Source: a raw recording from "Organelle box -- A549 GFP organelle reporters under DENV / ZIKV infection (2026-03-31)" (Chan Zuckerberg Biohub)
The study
Live A549 human lung adenocarcinoma cells, each well carrying one GFP-tagged organelle marker, are imaged in 3D every 6 h on a spinning-disk confocal, uninfected (two wells) or infected with dengue or Zika virus.

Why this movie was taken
It is one of many fields in an organelle-by-virus collection, not chosen for what it shows. This well received dengue virus. Left panel: GFP-tagged EEA1, an early endosome marker, as a maximum projection that may not span the whole cell depth, shown with gamma 0.7; the brightest parts can saturate. Right panel: label-free phase of the same field, one plane, reconstructed from brightfield. No channel reports which cells are infected, and the dose is not given. Four frames, at 0, 6, 12 and 18 h after the first; filming began a few hours after virus was added, exact delay not stated. 0.352 µm per pixel; GFP is reduced in size. Contrast is fixed; bleaching, drift and focus are not corrected. Cells can move, divide or detach unseen between frames. Other fields of this well, and uninfected and Zika wells, were filmed the same way.

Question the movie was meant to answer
Do the EEA1 signal and the cells' appearance or number change over 18 h in the dengue-infected well, and if so, how?

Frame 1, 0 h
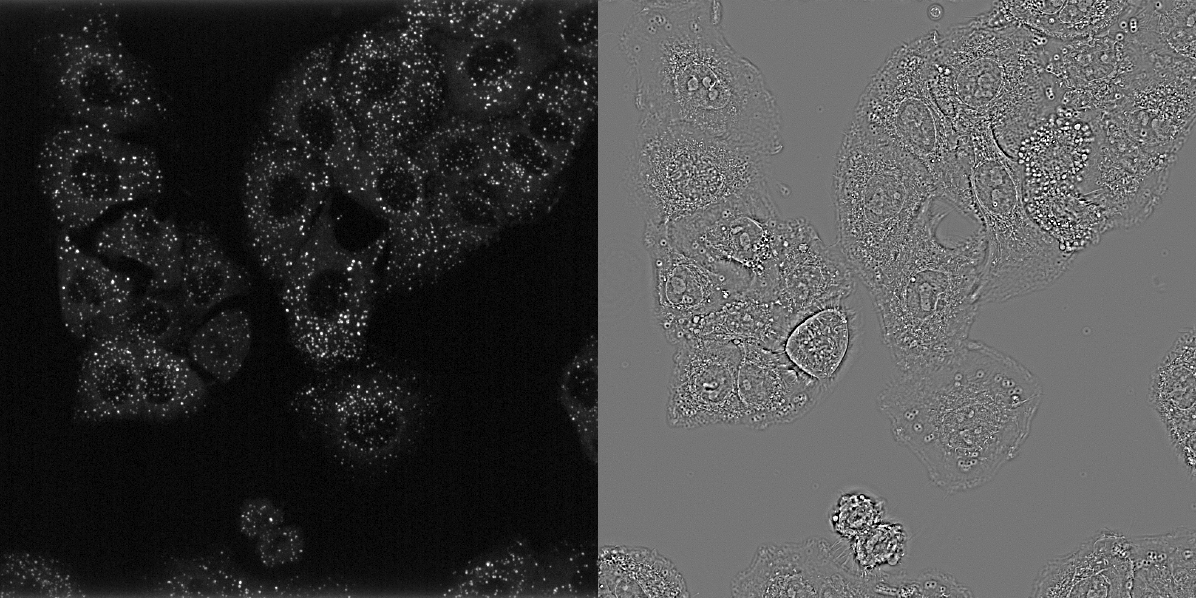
These A549 cells, flat lung epithelial cells growing in islands, are sorting newly internalised cargo through early endosomes. EEA1 cycles between the cytosol and endosome membranes, where it binds Rab5 and the lipid PI3P and tethers vesicles so they can fuse. The GFP-EEA1 accordingly marks many separate puncta over a faint cytosolic haze, with nuclei left as dark ovals. Puncta fill the cytoplasm of most cells, but their number and brightness differ between neighbours, and one cell at the lower tip of the large island packs them densely on one side of its nucleus.

In other work, single dengue particles pass through early endosomes and fuse mostly from late endosomes, nearly all within about 17 minutes (PMC2592694); replication then proceeds on ER membranes. Filming began hours after virus was added, so much of the first entry has probably passed; the movie tests whether later infection alters endosomes or cell survival. Nothing here identifies infected cells.

Most cells are spread and intact. One patch of the large island, lying over two nuclear shadows, is crowded with round vacuoles or droplets. EEA1 does not ring them, so they are probably not swollen early endosomes. A compact, sharp-edged cell beside the smaller island carries only dim puncta and no clear nuclear shadow, so it may be in mitosis. Two small, rough, rounded cells lie apart, either dying or recently divided.

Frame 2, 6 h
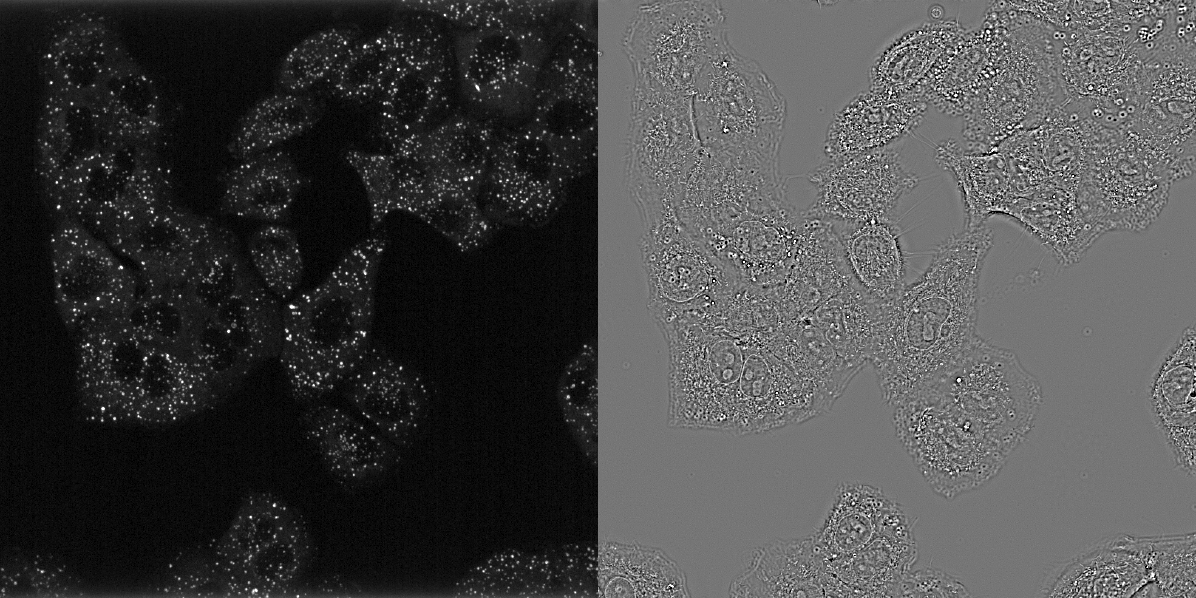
The cells keep growing and rearranging, with no sign of widespread virus-induced death. The two small rounded cells have flattened into an attached pair, which favours recent division over dying. The compact cell's place now holds spread cytoplasm with more than one nuclear shadow, as expected if it was finishing mitosis. The lone cell below the large island has become two cells within nearly the same outline, so it probably divided too.

The large island has opened by about 700 µm². Where broad cells lined its left edge, a chain of four narrower cells now stands, probably daughters of divisions missed between frames, though retraction alone would also narrow them. Fine threads, likely retraction fibres, cross the gap, suggesting that cells pulled back as contacts loosened. Meanwhile the smaller island has spread across the space between them and now touches the chain and the lower-tip cell, so the two islands are joining.

The heavily vacuolated patch is gone, yet two intact cells with ordinary EEA1 puncta occupy its place. They may be the same cells after clearing the vacuoles, or neighbours that replaced them.

EEA1 remains on separate puncta, so early endosomes persist without general clumping or loss. The lower-tip cell has stretched upward and its dense cluster has dispersed, probably as its shape and polarity changed.

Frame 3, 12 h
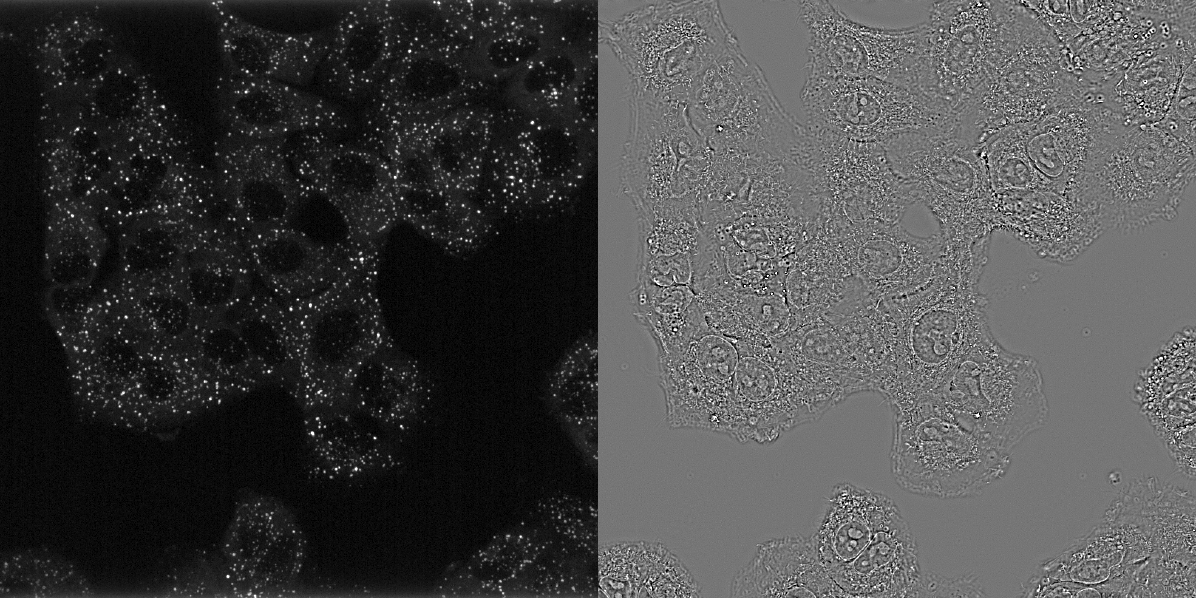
The cells have closed most of the opening, turning a loose chain into a nearly continuous epithelial sheet that now unites both islands. The four narrow cells have probably spread and flattened, joining neighbours on both sides, although six hours unseen prevents certain one-to-one matching. Broad, thin cytoplasm with clear nuclear shadows now occupies the gap, and the threads across it are gone. One pocket of roughly 80 µm², dark in EEA1 and smooth in phase, remains cell-free. This fits A549 cells extending lamellipodia into free space and re-forming contacts, and it makes the earlier loosening look like a temporary rearrangement rather than progressive virus damage.

EEA1 still marks separate puncta over cytosolic haze. The newly spread cells carry about 62 puncta per 1,000 µm², much as the narrow cells did at 6 h (63), so spreading has not visibly diluted their endosomes. No general clumping or loss of membrane recruitment appears.

The divided pair at the lower tip remains attached, and no wave of rounding or detachment is visible. Healthy-looking cells do not argue against infection: in other work, A549 cells that were all dengue-positive at 28 h looked like mock-infected ones (PMC3966871). Dengue may be replicating without obvious damage, or few cells here may be infected.

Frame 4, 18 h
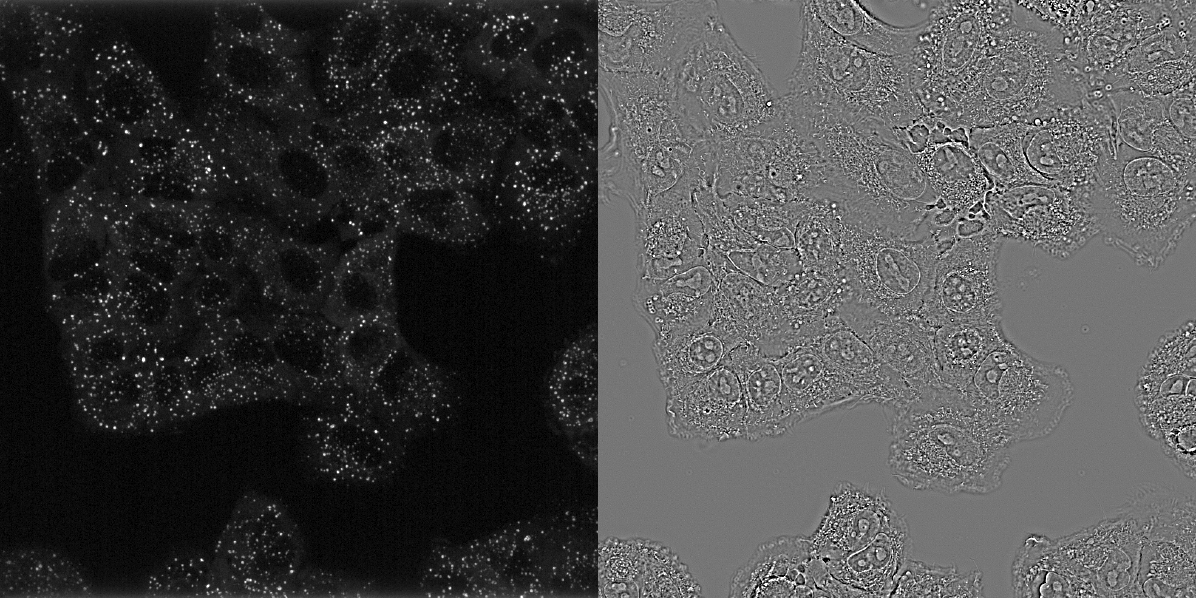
The cells are still growing and packing, and dengue has produced no visible wave of death by the last frame. More nuclei line the island's lower margin, where several smaller cells now sit side by side, as expected from unseen divisions plus crowding. At the top, spreading cells have closed the deep end of the cleft between the two lobes, but its upper part stays open.

Contacts have loosened locally around the former cell-free pocket. A compact cell there is bordered by several small, smooth gaps crossed by thick strands, so it or its neighbours probably contracted, leaving attachments behind. Similar small gaps have appeared among cells at the lower edge of the field. Division, ordinary rearrangement or early injury could each do this.

GFP-EEA1 still marks separate puncta, but the central sheet carries about 20% fewer detectable ones than at 12 h, while cells on its left keep bright ones. Puncta have not blurred, which argues against gross defocus. Across the field the cytosolic haze also fell slightly, so thinner cells or less GFP-EEA1 fit better than EEA1 leaving endosomes for the cytosol. Two other fields of this dengue well also lost puncta over this interval, whereas three uninfected fields from two wells did not. That makes ordinary bleaching or growth a weaker explanation, but one dengue well and no infection marker leave the cause open.

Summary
These A549 cells take up cargo and sort it in early endosomes, while the epithelial islands grow and remodel their contacts. EEA1 tethers endosomes for fusion, and its GFP signal stays on separate puncta over cytosolic haze in every frame.

At 0 h the cells form two main islands. A small rounded pair and a compact, possibly mitotic cell are also present. By 6 h the rounded pair has flattened, the compact cell's place holds spread cytoplasm, and the lone cell has become two, all consistent with division. The large island has opened, leaving narrow cells and thin threads, while its lower part meets the smaller island. By 12 h spreading cells have rejoined most of the sheet. By 18 h the lower margin is more crowded, and gaps crossed by strands surround one compact cell. Puncta look fainter and sparser in much of the central sheet. Cells cover about 54% of the field at 0 h and 70% at 18 h, and no wave of death appears.

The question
Partly. EEA1 remains punctate throughout, without general clumping or loss, but detectable puncta per cell area fall modestly, by about 12% from 0 to 18 h. Two other fields of the dengue well fall by 13 to 14%, whereas three fields from two uninfected wells hold level or rise by up to 10%, although their cells spread even more. Bleaching and ordinary spreading therefore explain it poorly. Puncta and haze dim together here, which suggests thinner cells or less GFP-EEA1 rather than release from endosomes. A difference between wells is not excluded.

Cell appearance changes through likely divisions, opening by 6 h, closure by 12 h, and local gaps at 18 h. Nuclei appear more numerous by the end, although cells crossing the field edge blur any count, and isolated losses could be missed. Islands in the uninfected fields also spread and merge.

The EEA1 decline is a candidate dengue effect, not a demonstrated one: infected cells are unmarked, there is one dengue well, and its fields are not independent. Survival is uninformative, since A549 cells all positive for dengue still looked normal at 28 h in other work (PMC3966871).

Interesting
1. The large island has a cell-free pocket at 0 h, opens through that area by 6 h, retains a pocket at 12 h and shows gaps nearby at 18 h. Cells there may adhere weakly or contract strongly, so the rearrangement may recur rather than end. I am moderately sure of the recurrence, not its cause. Minute-scale imaging with E-cadherin and myosin markers, plus viral staining, would test it.

2. The compact cell at 0 h has no puncta in the bright class, whereas the rounded pair has about seven. EEA1 recruitment may fall during mitosis and recover as daughters form; in other work, Rab5 endosomes on the mitotic spindle carry less EEA1 than those in the mitotic cytoplasm (PMC6163544). I have low confidence, because rounding changes what a projection captures. A DNA marker with full-depth imaging would test it.

3. A patch packed with round vacuoles or droplets at 0 h, not ringed by EEA1, is gone by 6 h, when two intact cells stand there. The cells may have cleared the vacuoles or been replaced; confidence in either is low. Droplet-rich cells also occur in uninfected wells, so dengue is not required. Lipid and lysosome dyes, viral staining and faster imaging would separate these.

